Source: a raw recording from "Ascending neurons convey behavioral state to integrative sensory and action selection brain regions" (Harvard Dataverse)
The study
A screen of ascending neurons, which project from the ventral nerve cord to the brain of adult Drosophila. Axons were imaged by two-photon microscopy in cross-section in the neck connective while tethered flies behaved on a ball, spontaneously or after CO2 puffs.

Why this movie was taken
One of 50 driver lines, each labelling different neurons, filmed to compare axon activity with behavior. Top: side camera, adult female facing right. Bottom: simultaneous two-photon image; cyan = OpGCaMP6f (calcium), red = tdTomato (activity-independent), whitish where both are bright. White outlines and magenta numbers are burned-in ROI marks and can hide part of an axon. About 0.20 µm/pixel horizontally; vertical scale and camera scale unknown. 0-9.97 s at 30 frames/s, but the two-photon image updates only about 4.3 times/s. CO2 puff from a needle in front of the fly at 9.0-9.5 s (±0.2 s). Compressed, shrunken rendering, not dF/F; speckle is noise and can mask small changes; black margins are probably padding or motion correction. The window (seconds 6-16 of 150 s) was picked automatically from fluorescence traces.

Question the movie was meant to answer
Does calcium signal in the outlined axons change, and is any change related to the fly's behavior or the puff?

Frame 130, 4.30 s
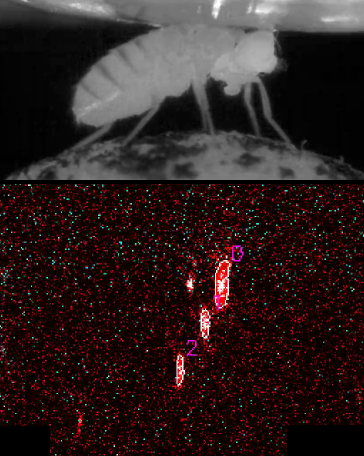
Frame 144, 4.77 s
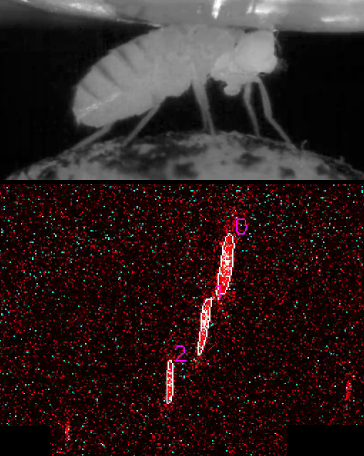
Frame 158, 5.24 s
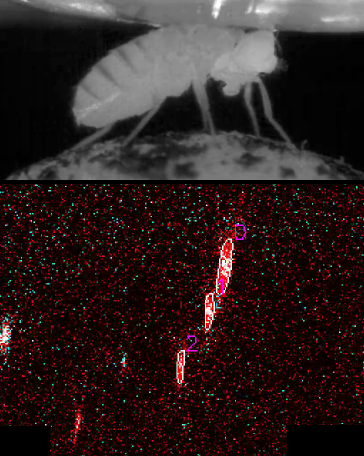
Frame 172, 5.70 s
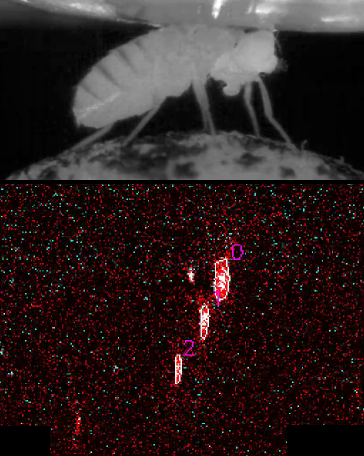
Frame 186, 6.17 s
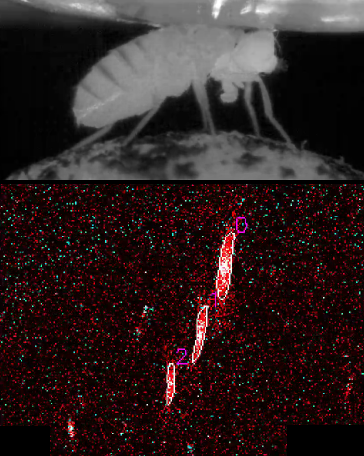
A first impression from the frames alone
The connective repeats an ordered sequence of configurations about every 1.4-1.7 s, mostly while the fly stands still. Seen: the processes that enter and leave the section do so in a repeating order. (1) The double-labelled process beside axon 0 appears (updates near 4.13, 5.54, 7.17 s). (2) At the next update axon 0 is long and tilted with that process still present (4.37, 5.77, 7.40 s). (3) The process fades, axon 1 lengthens and a faint, mainly tdTomato process appears at the opposite edge (4.60, 6.00 s). (4) The bright far-edge process returns (4.83, 6.24 s, and again at 7.94 s once the legs move). The process beside axon 0 and the bright far-edge process are almost never clearly present together. Visible feet and ball are nearly still from 3.4 to 7.4 s, so stepping is not needed. Earlier notes describe back-and-forth motion but not its order or regularity. Inference: an internal rhythm, such as heart or hemolymph pulsation, gut or crop contraction, or pharyngeal pumping, moves the connective. Modest calcium fluctuations on this time scale, such as axon 1 brightening at 4.83 and 6.24 s, may be phase-locked motion artefacts.

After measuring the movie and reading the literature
Neck nerve sways in one still fly
In one fly standing almost still for four seconds, nerve fibres in the neck shifted down and back in a repeating order about every 1.5 seconds, over two to three cycles; whether that is the true rhythm or a faster beat seen through a slow microscope scan could not be decided.

The deciding test is missing. Only a different frame rate, or raw line-timed data, could tell a true 1.5 s rhythm from an aliased one, and neither is available. The organ causing the motion was not recorded either.

What is seen, in one fly and 18 images covering about 2.6 cycles, is clear. While the fly stands, the labelled axons sink and rise, and neighbouring processes enter and leave in a repeated order. Images resemble each other again after 6-7 and 13 updates; 0 of 5,000 shuffled orders matched, although a stricter noise model was not tried. The repetition was not shown once the legs moved.

What the period means is open. Each image takes about 0.23 s and is scanned from top to bottom, by the authors' account. A slow motion of the whole nerve should make lower axons lead slightly. They lag, by 62 degrees over 100 rows. A common motion near 3.64 Hz, just under the image rate, predicts a lag and fits vertical position with R2 0.84-0.91, against 0.60-0.71 for a slow common motion.

Several measurements speak against being sure. The lag is about half of the full-frame prediction. The fitted stretch, 8-15%, lies between the slow (4%) and aliased (22%) predictions. The higher R2 used an unknown scan dead time. A slow motion with tissue lag can imitate the same phases. Reversed scanning or another alias fits nearly as well. The camera showed no reliable 3.6 Hz motion. I put this alias at about 0.5, a true slow tissue rhythm at 0.4, and other scan assumptions at 0.1.

Of four other movies, one (SS30303) shows a connective rhythm, at about the 0.87-0.89 Hz of its visible proboscis extensions. This is covariation in one fly at a different period, not a repeat of the finding. In SS29633 the proboscis also emerges, but its few movements do not keep time with the cycle. Heart or pharyngeal pumping are possible and untested. Gut and crop are less likely, because the referenced method removes much of the foregut.

Calcium contamination is supported in one of three axons only, on a saturated display.

Excerpting matters: this is a 10 s window chosen from fluorescence traces, with only four quiet seconds. Slow sampling could have produced the period; compression and possible warping could alter shapes. It cannot have invented all motion, since processes appear and vanish. The paper already acknowledges movement and top-bottom artefacts, and raster artefacts from organ motion are well known. What remains new is a narrow caution about one resting fly.

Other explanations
(a) True slow rhythm (~0.66 Hz) with non-rigid tissue lag: about 0.4. For: the repeat; simplest reading of the sequence; half-size lag and intermediate stretch. Against: needs about 82 degrees of tissue lag per 100 rows. Camera power at 0.7-0.8 Hz does not support it, because ball and tether-reflection controls share it.
(b) Bottom-to-top scanning in the rendered panel: slow R2 0.80, ~4.9 Hz 0.64-0.90. Against: the authors' stated direction. Panel orientation was not independently proven.
(c) Another alias, e.g. ~7.9 Hz top-down: R2 0.88 at 40% fill, 0.16 at full fill. Not excluded. (b) and (c) together about 0.1.
Possible drivers, each compatible with slow or aliased timing:
(d) Visible proboscis extension: covaries with the connective in SS30303 (r 0.56-0.74), one fly. In SS29633 its steps (3.8, 4.95, 6.1 s) do not match the cycle and |r| is 0.47-0.48 at inconsistent lags. Unlikely direct driver; hidden pharyngeal pumping not excluded.
(e) Heart/hemolymph: untested; no usable rate obtained.
(f) Gut/crop: less likely, since the referenced method removes proventriculus, crop and salivary glands.
(g) Stepping: unlikely.
(h) Registration or held frames: every update is a new image; pure translation cannot make processes enter or leave. Optic-flow warping could alter shape and lag and is not excluded.
(i) Unordered noise: rejected against shuffling.

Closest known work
Nearest: PMC10076225 (opened), same data, states motion and top-bottom artefacts. PMC7187339 (opened by passages), heartbeat, breathing and peristalsis move tissue and raster scans give intraframe artefacts; general review, mainly mammals. What is left as new: only the ordered cycle in one resting fly and the possible alias; not found in the passages and searches made.
PMC6197219 (opened by passages): same lab and preparation; walking-related vertical motion motivated coronal sections; gut resected. No rest rhythm in passages returned.
PMC9411199 (opened by passages): implanted flies infrequently showed movements of respiratory or digestive tissues that could occlude the VNC. Differs: occlusion, no timed cycle of neck axons.
PMC11616994 (opened by passages): cibarial pumping, about 5 Hz in a double mutant; a candidate driver, no neck imaging.
PMC13739268 (opened by passages): heartbeat in tethered flies; no numerical baseline rate in passages.
PMC4087024 (opened by passages): fly heart calcium; no usable rate.

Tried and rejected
Camera motion by body part, all-pixel components and multitaper line tests: no convincing 0.66, 3.6 or 4.9 Hz body rhythm. Head x (F 9.0) and proboscis y (F 7.3) are marginal near 3.6 Hz; ball and tether controls share the slow power; 7.5/15 Hz lines are probably compression. The method found the large SS30303 proboscis rhythm, but its power for sub-pixel motion is unknown, so this is not a negative. Blob tables too noisy; one script crashed. First rolling-scan fit used hand-copied outline edges (3.64 Hz R2 0.62-0.69, slow 0.44; reverse scan slow 0.59-0.63); replaced by registration. Calcium test inconclusive. Heart-rate searches gave no usable number. Not run, and no tool calls remain: confidence intervals on lag, autocorrelated-noise null, a slow model with free tissue lag compared formally.

